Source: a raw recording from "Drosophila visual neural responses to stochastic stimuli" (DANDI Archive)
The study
The authors alter ion channel expression in single cell types of the fly's motion-detection circuit, image neurons in the optic lobe of living flies by two-photon microscopy during visual stimuli, and ask how input timing relates to the speed tuning of motion detection. Mi1 is an excitatory medulla input to the direction-selective T4 cells.

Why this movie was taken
It is one of many recordings in the collection, made to measure Mi1 responses; nobody chose it for what it shows, and it may be uneventful. This female fly carries RNAi against the sodium channel para in Mi1. Mi1 expresses GCaMP6f (brighter when calcium rises). One fluorescence panel; clip time 0 to 59.69 s, 195 frames, each averaging 4 raw frames (about 0.31 s per frame, assuming 13 Hz; the file also says 3 Hz, taken to be an error). It is an excerpt from near the end of the recording. Frames appear already motion-corrected; 223 raw frames shifted by over 8 px were moved back, so black margins and jumps can occur. Smoothed 1 px, fixed contrast, no bleaching correction. Horizontal stripes or uniform flicker are probably stray stimulus light. Scale, orientation and the stimulus during the clip are not recorded.

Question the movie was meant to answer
How does calcium in Mi1 neurons of this genotype vary over time during a visual-stimulus session?

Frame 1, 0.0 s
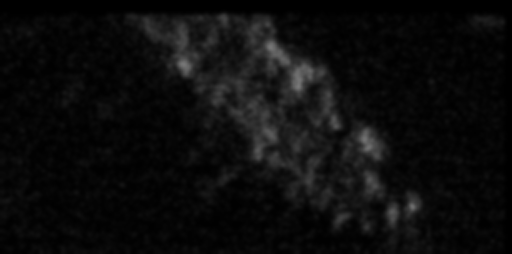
Mi1 neurons repeat once per column across the fly's medulla, so this band is probably many neighbouring cells cut through their layered arbors. From other work, each Mi1 takes input from lamina cells, chiefly L1 and also L3 [PMC8967382], has arbors in layers M1, M5 and M9-10 [PMC6845231], and releases acetylcholine onto T4 dendrites from the deepest. L1 releases glutamate, which inhibits Mi1 through chloride channels; brightening reduces that release, so Mi1 depolarizes, voltage-gated calcium channels open and GCaMP6f brightens. Losing the glutamate-gated channel in Mi1 alone spares its light responses, and GABA also contributes, so inhibition is lifted by parallel routes [PMC6845231]. T4 compares this input with others arriving at different times, so Mi1 kinetics help shape its speed tuning. Para RNAi should reduce the sodium current that could amplify or speed Mi1's voltage changes; knockdown strength cannot be judged here.

At this moment, the arbors show a moderate, uneven GCaMP6f signal: compact patches line both edges of the band, with fainter neurites between, consistent with two synaptic layers joined by thin axons, although which layers they are is uncertain. Brighter patches could hold more calcium, or simply more membrane or indicator in the focal plane, so one frame cannot show which cells are active. It serves as the reference for later changes, not as proven rest.

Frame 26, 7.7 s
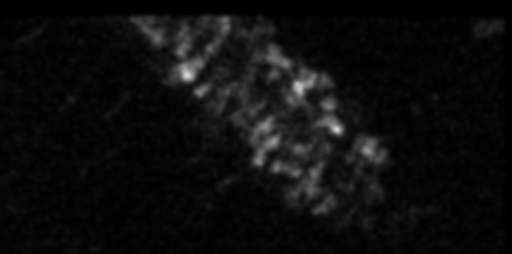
Mi1 neurons across much of the band gained calcium briefly, lost it, then regained it together. GCaMP6f rises at 0.3 s, drops sharply by 1.2 s and, apart from short partial recoveries near 3.1 and 4.3 s, stays low until its minimum at 5.2 s. It then rises steeply by 6.5 s in patches along both edges and in the neurites between, and stays high at 7.7 s. The clip therefore opened in an elevated state rather than at rest.

The same patches dim and return, so changing calcium explains this better than a lost focal plane, though some focus shift may add to it. Light increments probably relieved inhibition, largely from L1, in many columns at once, and the depolarization opened calcium channels in both arbor layers. The earlier fall would reflect renewed inhibition and calcium clearance. Cells at the lower end of the band, bright at 0.0 and 1.2 s, stay dim at 7.7 s, so columns differ, perhaps in what they view. Mi1 in this para-RNAi fly therefore still generates clear calcium signals.

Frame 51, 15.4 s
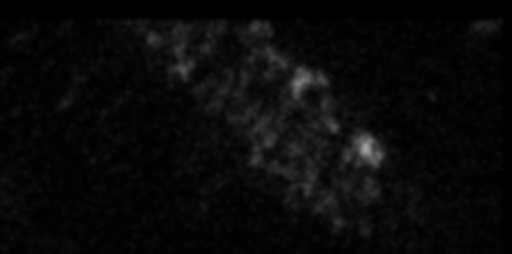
Mi1 neurons held calcium high for several seconds, with one partial dip, then lost it across the band. GCaMP6f sags around 7.7 to 8.0 s and climbs again to a second peak near 8.6 s, when the cluster at the lower end of one edge is at its brightest. By 10.2 s that cluster has faded while patches nearer the top stay bright, so columns do not fall in step. By about 11 s both arbor layers and the neurites between have collapsed.

GCaMP6f usually decays within a second after brief calcium entry, so a signal this long probably needed sustained or repeated excitation, and the dip favours repetition. The collapse would fit renewed L1 inhibition, with calcium channels closing and pumps clearing calcium, but the stimulus is unknown.

Recovery is selective: from 12.9 to 15.4 s, two clusters along one edge brighten while the opposite edge stays dim. A few columns may be receiving local light increments, or calcium may be rising mainly in one arbor layer; uneven indicator could exaggerate the contrast, but would not by itself explain the rise.

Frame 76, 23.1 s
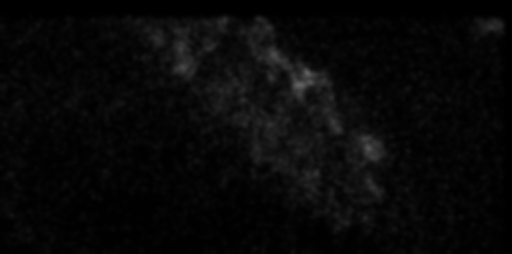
Mi1 neurons underwent another band-wide calcium rise, probably a strong graded depolarization, held it for about two seconds, and then let it subside unevenly. Within 1.2 s GCaMP6f climbs steeply in both edges and the neurites between them. The edge that was dim at 15.4 s lights strongly at 16.6 s, so that arbor layer is responsive; its dimness probably reflected weak drive. Thin parallel processes outside the band brighten too, spaced like one per column, so they are probably Mi1 axons or cell-body fibres sharing the calcium rise.

Calcium stays high to 18.8 s, falls by 19.1 s, recovers partly at 20.3 to 20.6 s, and collapses by 21.5 s. Timing differs between columns: the lowest patches brighten modestly at 19.4 to 19.7 s while the middle arbors are falling. One cluster beyond a gap along the edge dims at 19.1 s while its neighbour stays bright, rebrightens at 20.6 s, and outlasts it at 21.8 s. Column-specific light input, relieving or restoring L1 inhibition locally, would explain this, although slight focus shifts may contribute. Fast, widespread rises remain possible in this para-RNAi fly, but without controls their normality is unknown.

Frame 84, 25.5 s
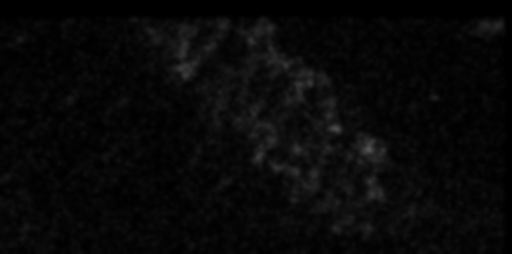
Mi1 neurons stay in a mostly low-calcium state, with at most one small, brief rise. GCaMP6f dips at 23.4 s, brightens modestly along both edges and in the neurites between at 24.6 s, and is low again by 25.2 s. A rise this short fits GCaMP6f kinetics and could reflect a brief lifting of L1 inhibition across many columns. However, it stands out in a single frame and is far weaker than the earlier band-wide rises, so a focus shift could account for part of it.

A small spot at the end of one edge argues for that caution: it stands out at 24.0 and 25.5 s, when the arbor texture is crisp, and softens at 24.3 and 25.2 s, so tissue movement probably drives its flicker.

By 25.5 s the arbor patch that led at 23.1 s has dimmed, whereas the cluster beyond the gap remains relatively bright. That column may keep some excitatory drive, or simply hold more indicator.

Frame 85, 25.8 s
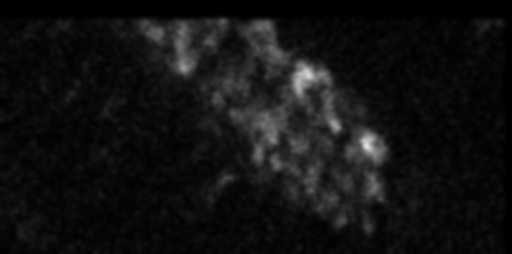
Mi1 neurons across the band have just taken up calcium together, going from their low state to a strong rise within about one 0.3 s frame. GCaMP6f brightens in both arbor layers and the neurites between, and a thin process outside the band appears too. The diffuse glow of the whole field, even far from the arbors, brightens by about half in the same frame. That gain is less than a tenth of the arbors' own rise, so it cannot create the signal; it is probably stray stimulus light and so suggests that the screen became brighter.

The synchrony therefore probably reflects a light increment seen by many columns, lifting inhibition from Mi1, largely from L1, so that voltage-gated calcium channels open. Over the preceding 25 s, small rises in the same glow also tended to come one frame before rises in Mi1 calcium, which supports a shared visual drive. The rise is steeper than the faint one at 24.6 s, and shows fast calcium entry in para-RNAi cells, though frame averaging hides the exact onset.

The cluster beyond the gap, which earlier kept its own timing, now rises with its neighbours and is among the brightest, so it shares this drive. It may also hold more indicator.

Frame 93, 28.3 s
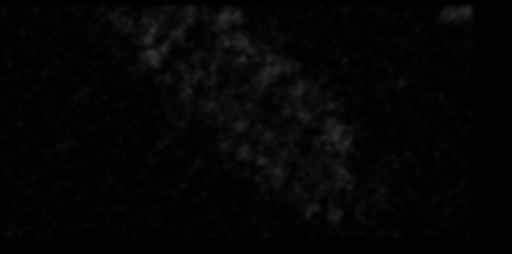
Mi1 neurons completed a calcium transient and returned to a low state. GCaMP6f climbs further to 26.2 s, when most of both arbor layers and the thin processes outside the band are brightest, then falls to half in about a second and is nearly lost by 28.0 s. The field's diffuse glow, probably stray stimulus light, stays high until 27.4 s and drops everywhere at 27.7 s to below its earlier level. Calcium therefore starts to fall while the light is still high and is lost as it dims. In other flies Mi1 likewise answers a sustained full-field flash with a transient that relaxes to a plateau, and GABAergic C2 feedback sharpens it [PMC13211874]. Renewed inhibition at dimming would close calcium channels while pumps clear the calcium.

Clearance is uneven. The lower end and thin processes dim first, while arbors nearer the top stay brighter through 27.4 s. The cluster beyond the gap, which outlasted its neighbour at 21.8 s, now fades almost in step with the arbors across the gap. Its timing therefore varies between events, favouring changing local input over a fixed difference in indicator.

The image jump at 27.7 s is a reset of frame alignment: the tissue keeps nearly the same place in the scanned field, so the jump is not evidence of movement.

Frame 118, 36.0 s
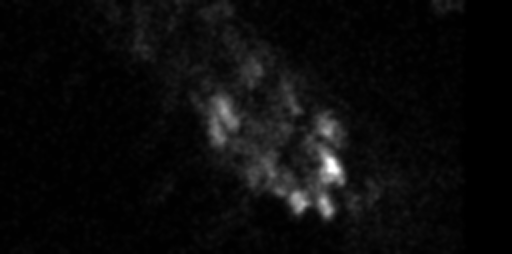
Mi1 neurons stayed mostly in their low-calcium state for about seven seconds, the longest quiet stretch so far, and then the lower end of the population was recruited. From 28.3 to 35.1 s GCaMP6f stays faint in most of both arbor layers, while the diffuse stray light stays low and steady, so the screen is probably darker. Weak local rises interrupt the quiet: the cluster beyond the gap brightens about threefold at 30.2 s and fades within a second, and the lowest patches brighten faintly at 32.0 to 32.6 s, followed by that cluster at 32.9 to 33.2 s. The rest of the band does not change with them, so small local inputs explain them better than focus.

At 35.4 s the lowest patches on both edges jump to a strong signal, still almost alone at 35.7 s. By 36.0 s calcium has also risen along the lower half, first and most strongly on one edge, while arbors nearer the top remain dim. Because medulla columns map visual space, a light increment probably reached the lowest columns first, lifting L1 inhibition there. The upper arbors responded at 26.2 s, so absent indicator or failed excitability cannot explain their silence. Both layers rising together at the lowest end fits depolarization spreading through whole Mi1 cells, although single cells cannot be traced.

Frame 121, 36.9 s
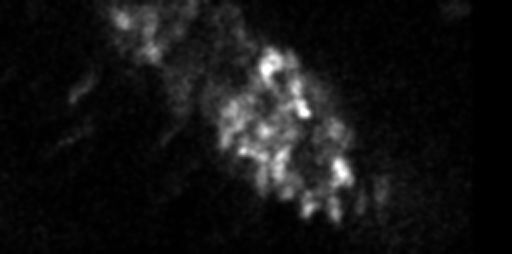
Mi1 neurons are being recruited in sequence: the calcium rise that began in the lowest columns at 35.4 s takes in most of the band within about 1.5 s. By 36.3 s GCaMP6f has jumped in the middle arbors and the neurites between the layers, and it strengthens at 36.6 s. The uppermost arbors of one edge, beyond a dimmer stretch, brighten clearly only by 36.9 s, as the lowest patches start to fade. The dim stretch and the upper arbors of the other edge have hardly joined.

The thin processes outside the band tend to follow the same order: a lower one shows first, the upper ones are clearest at 36.9 s. A light increment sweeping across visual space could release neighbouring columns from L1 inhibition in turn, though differing response delays could also do this.

The upper columns that were silent at 36.0 s are thus late rather than excluded. Texture is smeared at 36.0 s and crisper at 36.3 s, which exaggerates single bright points, but the total signal of each patch rises too, and the later upper rise comes while the middle arbors keep their pattern.

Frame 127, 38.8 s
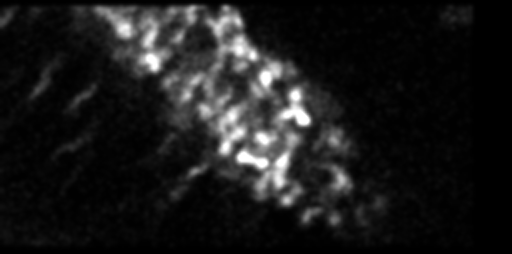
Mi1 neurons let calcium fall only partway, then a second rise passed from the lowest columns to most of the band, so this event is repeated excitation rather than one pulse. GCaMP6f dims in the middle and upper arbors by 37.5 to 37.8 s and also falls in the lowest patches. The lowest patches rebrighten first, peaking near 38.2 s, while the upper arbors are only beginning to recover. By 38.8 s the lowest are fading again, and signal has jumped in both edges, the neurites between and the thin processes outside.

Texture alternates between soft and crisp, so tissue motion contributes to its look. But 37.2 and 38.8 s share nearly the same fine pattern, and the middle and upper arbors are clearly brighter at 38.8 s while the lowest patches are dimmer. Calcium has therefore probably shifted between column groups, which a uniform light artefact would not do. The dim stretch below the uppermost arbors and the upper arbors of the other edge, barely active in the first sweep, now brighten too, so those columns are responsive.

A second light increment crossing the columns in the same direction, lifting L1 inhibition in turn, would explain this order.

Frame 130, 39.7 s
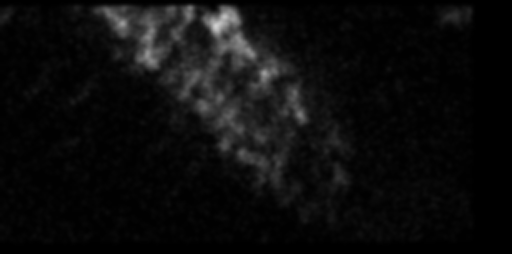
Mi1 neurons are losing calcium in the same spatial order in which the 36 s event recruited them: lower columns first, uppermost last. Between 38.8 and 39.4 s, frames with nearly the same crisp texture, GCaMP6f falls clearly in the lower and middle arbors of both edges, while the uppermost arbors hold or brighten, especially along one edge. The thin processes outside the band agree: the lower one beside it almost disappears by 39.4 s while an upper one remains. By 39.7 s the whole band has dropped, with the uppermost cluster still brightest.

This strengthens the idea of a second excitation passing from lower to upper columns, probably a light increment moving across visual space, with L1 inhibition returning behind it and calcium being cleared. Differing decay rates between columns could also contribute. The steep last drop coincides with softened texture, so tissue movement probably exaggerates it; 39.1 s is blurred too and says little about single patches.

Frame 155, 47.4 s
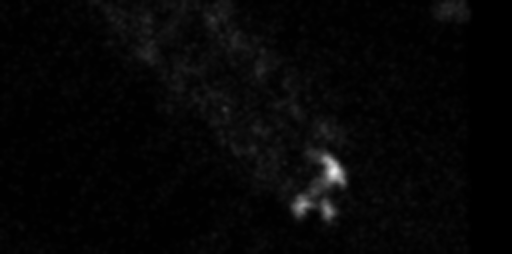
Mi1 neurons cleared the rest of their calcium by 40.9 s and then stayed mostly low for about four seconds, apart from a faint, brief rise in the lowest patches at 41.2 s. Only columns at the lower end were then excited, twice. From 45.2 to 45.8 s GCaMP6f rises modestly in the lowest patches; at 46.2 s, as these dim, the cluster beyond the gap brightens, and both fade by 47.1 s without the rest joining. At 47.4 s the lowest patches jump to an intense signal within one frame while the rest of the band stays dark.

The bright arbors at 47.4 s lie on both edges, joined by a fainter bridge across the band. This fits one or a few Mi1 cells depolarizing through both arbor layers and the connecting axon. The weaker first event ran from the lowest columns upward, like the 36 s sweep, but died out at the gap. A small or faint bright feature probably lifted L1 inhibition locally, and a new, stronger increment reached the lowest columns at 47.4 s. Tissue movement would hardly brighten so few arbors this strongly. These para-RNAi cells can therefore still give strong, spatially confined responses.

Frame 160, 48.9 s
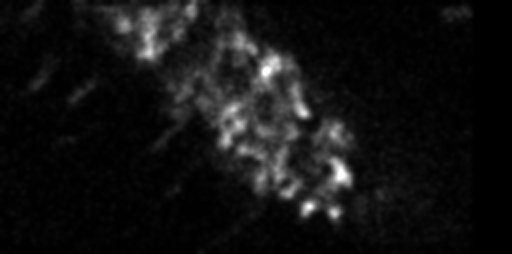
Mi1 neurons are again recruited from the lower columns upward, repeating the 36 s order. Only the lowest arbors carry high calcium through 47.7 s. By 48.0 s GCaMP6f rises across the lower part of the band, including the cluster beyond the gap; by 48.3 s it extends up one edge, by 48.6 s the middle arbors are strong in both layers, and by 48.9 s the uppermost cluster shines. The thin processes outside agree: a lower one shows by 48.6 s, while the upper ones become clear only at 48.9 s.

Texture sharpens at 48.6 s, which probably exaggerates that step, but the upper arbors keep brightening between two similarly crisp frames. A bright edge moving across visual space, lifting L1 inhibition column by column, probably explains this. Fixed response delays fit less well, since the 25.8 s rise was nearly simultaneous. The lowest patches stay bright throughout, so their columns probably remain excited while the rest join. The weaker rise at 45 to 46 s also began in the lowest columns but stopped at the gap, so this time a larger or stronger feature probably drove the full spread.

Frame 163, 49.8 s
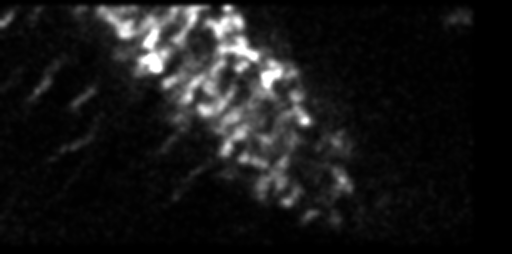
Mi1 neurons have carried the excitation on to the upper columns while the lower ones begin clearing calcium. Between 49.2 and 49.8 s, two similarly crisp frames, GCaMP6f rises strongly in the upper arbors of both edges and the neurites between, yet falls in the lowest arbors and the cluster beyond the gap. A focus shift or stray light would not easily produce these opposite changes; the softer 49.5 s frame says little about single patches. The upper thin processes remain clear, and another beside the upper band strengthens.

This supports a bright feature moving across visual space: L1 inhibition probably lifts in the upper columns and returns in the lower. The lowest columns' sustained calcium, noted at 48.9 s, is therefore now ending.

The sweep is not perfectly orderly. The dim stretch below the uppermost cluster fills in after that cluster, perhaps because its columns have weaker or slower input, or less indicator in focus.

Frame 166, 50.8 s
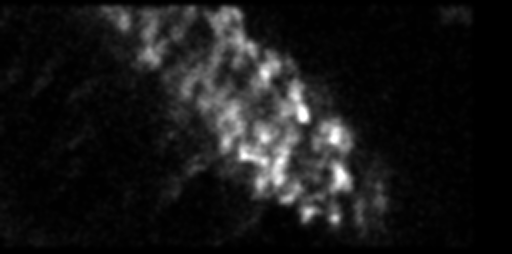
Mi1 neurons now pass the excitation back down the band: upper columns lose calcium while lower ones regain it, reversing the 48.0 to 49.8 s order. Between the crisp frames at 49.8 and 50.5 s, GCaMP6f rises in the lower-middle arbors and the cluster beyond the gap. Between the softer frames at 50.2 and 50.8 s, the upper arbors of both edges fall steeply while the lowest patches brighten strongly. These opposite changes rule out a focus shift or stray light as the main cause. The thin processes agree: the upper ones fade, a lower one strengthens by 50.5 s, and a still lower one is faintly visible at 50.8 s.

Because the same columns now respond in the opposite order, fixed latencies or decay rates cannot set the sequence. A bright feature that reversed direction, or a second one moving the other way, probably lifts L1 inhibition in the lower columns as it returns above. The lower columns recovered within about a second of clearing, so these para-RNAi cells can be re-excited quickly.

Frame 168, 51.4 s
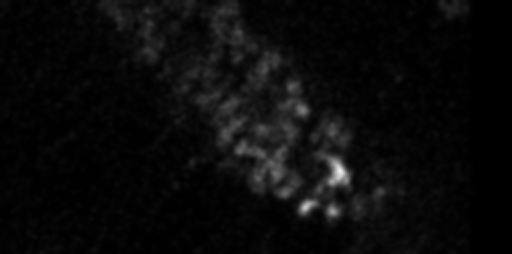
Mi1 neurons finish the downward sweep: calcium clears from the upper, middle and lower-middle columns, leaving only the lowest ones strongly active. GCaMP6f drops steeply in both arbor layers by 51.1 s and further by 51.4 s, and the cluster beyond the gap, bright at 50.8 s, fades too. Meanwhile the lowest patches hold or brighten at 51.1 s and only begin to dim at 51.4 s. The thin processes fade, a lower one lasting faintly to 51.1 s.

The arbor pattern stays recognizable and the lowest patches do not share the first drop, so a focus shift or stray light cannot be the main cause. L1 inhibition probably returns behind a bright feature leaving toward the lower columns' visual field, closing calcium channels while pumps clear the calcium. Most of the loss takes about 0.6 s, so excitation there probably ended abruptly, and para-RNAi cells can clear calcium quickly. Slower decay in the lowest columns could add to their persistence.

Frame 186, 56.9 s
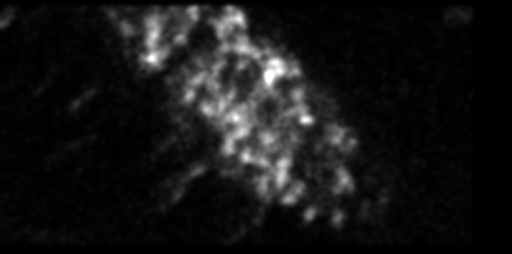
Mi1 neurons finished clearing calcium, stayed low for about four seconds, and then took it up again from the lower columns into the whole band. The lowest columns, still strongly active at 51.4 s, lose most of their GCaMP6f signal by 52.3 s and remain dim in the crisper 53.2 s frame. Focus loss therefore cannot explain the whole drop, and the fast fall makes unusually slow decay there less likely. A diffuse haze beyond the lower end peaks last, near 52.3 s, as if out-of-focus cells there were the final ones excited.

The new rise starts at 56.6 s in the lower arbors and a lower thin process while the upper band is still dark. By 56.9 s calcium has risen in both arbor layers, the neurites between and several processes outside, so recruitment is faster than at 36 or 48 s but again begins low. The separate patch far from the band and the field's stray light barely change, so neither refocusing nor stray light explains it well. A light increment crossing the columns quickly, lifting L1 inhibition, probably opened calcium channels.

The rise is strongest in upper and middle arbors. The lowest patches and the cluster beyond the gap respond only moderately, though they were among the first, so they are probably driven more weakly or more briefly.

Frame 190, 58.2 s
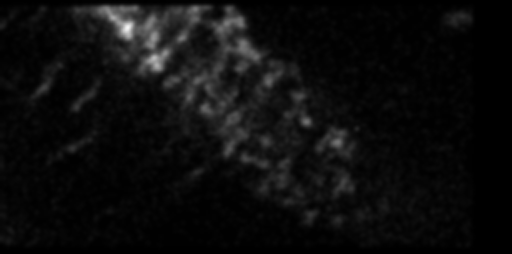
Mi1 neurons pass this excitation from lower to upper columns, then clear calcium in the same order. Between 56.9 and 57.5 s, two similarly crisp frames, GCaMP6f falls in the lowest patches and the cluster beyond the gap while the upper arbors of both edges brighten. By 58.2 s the middle arbors and the neurites between have collapsed, most steeply after 57.5 s, and strong signal remains only in the uppermost arbors, mainly along one edge. The thin processes agree: a lower one, clear to 57.5 s, nearly vanishes, while upper ones appear by 57.5 s and persist.

A bright feature crossing visual space, with L1 inhibition returning behind it, probably explains this, as at 36 and 48 s. The lowest patches had already passed their peak by 57.2 s at less than half their level near 51 s, so their drive was both early and weaker.

The cluster beyond the gap looks slightly brighter again at 58.2 s, but the change is small and the separate distant patch fluctuates as much from frame to frame, so this is uncertain.

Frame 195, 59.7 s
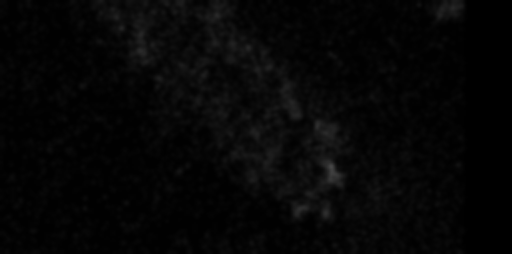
Mi1 neurons end the clip by clearing calcium from the upper columns while a small group of lower columns is briefly and weakly re-excited. GCaMP6f falls steeply in the uppermost arbors and thin processes between 58.2 and 58.5 s, then declines more slowly. Meanwhile the cluster beyond the gap brightens at 58.5 s, and the next patch down the same edge rises to a modest peak at 58.8 to 59.1 s, little more than a third of its 51 s level, with a smaller rise in the lowest arbors at 58.8 s. By 59.7 s nearly all have faded, the lowest patches last.

These opposite changes suggest real calcium entry, and the cluster's slight brightening at 58.2 s was probably its start. The distant patch stays visible to the end, so the final loss is not simply lost focus, though softer texture adds to it.

A weak or small bright feature probably lifted L1 inhibition there briefly. It seems to pass toward the lower columns, unlike the small upward rise at 45 to 46 s, but faint spots past the lower end brighten at 58.5 s too, so the direction is uncertain. Across the clip, these para-RNAi cells keep repeated, column-specific calcium responses; whether para loss slows or weakens them needs controls and the stimulus record.

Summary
Mi1 neurons, one per medulla column, turn local brightening into depolarization: in other work, reduced L1 glutamate release helps lift inhibition, in parallel with GABA routes [PMC6845231], calcium channels open and Mi1 excites T4. Here GCaMP6f reports repeated calcium rises in both arbor layers and the neurites joining them. Calcium fell to a low near 5.2 s, stayed high from about 6 to 10 s with a dip near 8 s, and collapsed by about 11 s. Band-wide rises followed from 16.6 to 18.8 s and, briefly, at 25.8 to 26.2 s, then the cells stayed mostly quiet for about seven seconds. From 35.4 s, activity moved between column groups: upward at 35.4 to 36.9 s, upward again at 38.2 to 39.4 s, upward at 47.4 to 49.8 s, downward from 50.2 to 51.4 s, and quickly upward at 56.6 to 58.2 s. Small groups of lower columns rose alone, weakly, at 45.2 to 46.5 s and 58.5 to 59.1 s. By 59.7 s most cells had cleared their calcium. Moving bright features probably drove the sequences, with inhibition returning behind them.

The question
The movie answers the question partly. It shows clearly that calcium in these para-RNAi Mi1 cells alternates between quiet periods of several seconds and strong rises, some brief, some sustained, some regional. Two regimes differ: before 27.7 s calcium fluctuates over the whole band above a raised floor, while diffuse stray light flickers; afterwards the light is low and steady, the calcium floor falls by about a third, and ordered sweeps appear. A change of visual stimulus probably explains this. Nearly synchronous recruitment is best seen at 25.8 s, opposite changes in upper and lower columns between 49.8 and 50.8 s, and clearance at 59.7 s. Exact amplitudes and kinetics are less certain: tissue motion smears texture, frames average about 0.3 s, and GCaMP6f filters faster signals. Without the stimulus record, controls or a measure of knockdown, the movie cannot show whether para loss slows or weakens Mi1, or how it affects speed tuning.

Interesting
First, the order of recruitment reverses within seconds (47.4 to 49.8 s against 50.2 to 51.4 s), so fixed column delays cannot set it. It probably traces motion across visual space. I am confident of the reversal, moderately of the cause; mapping each column's receptive field and aligning it to the stimulus would test it.

Second, both arbor layers and the thin processes outside the band often brighten together (38.8 s). Depolarization may spread through whole Mi1 cells even with reduced para, or calcium may enter each compartment separately. Confidence is moderate for the shared timing and low for the mechanism, because single cells are not traced. Sparse labelling with voltage and calcium imaging, plus confirmed para loss, would separate these.

Third, stray light steps up across the field at 25.8 s, when all columns rise together, and falls at 27.7 s, but calcium begins to decline from 26.2 s, while the light is still high. Mi1 may relax during a sustained full-field increment, as reported in other flies [PMC13211874], or the pattern on the screen may have changed. Confidence is high for the timing and moderate for the link to the screen; a photodiode record with repeated full-field steps, in this genotype and controls, would test it.

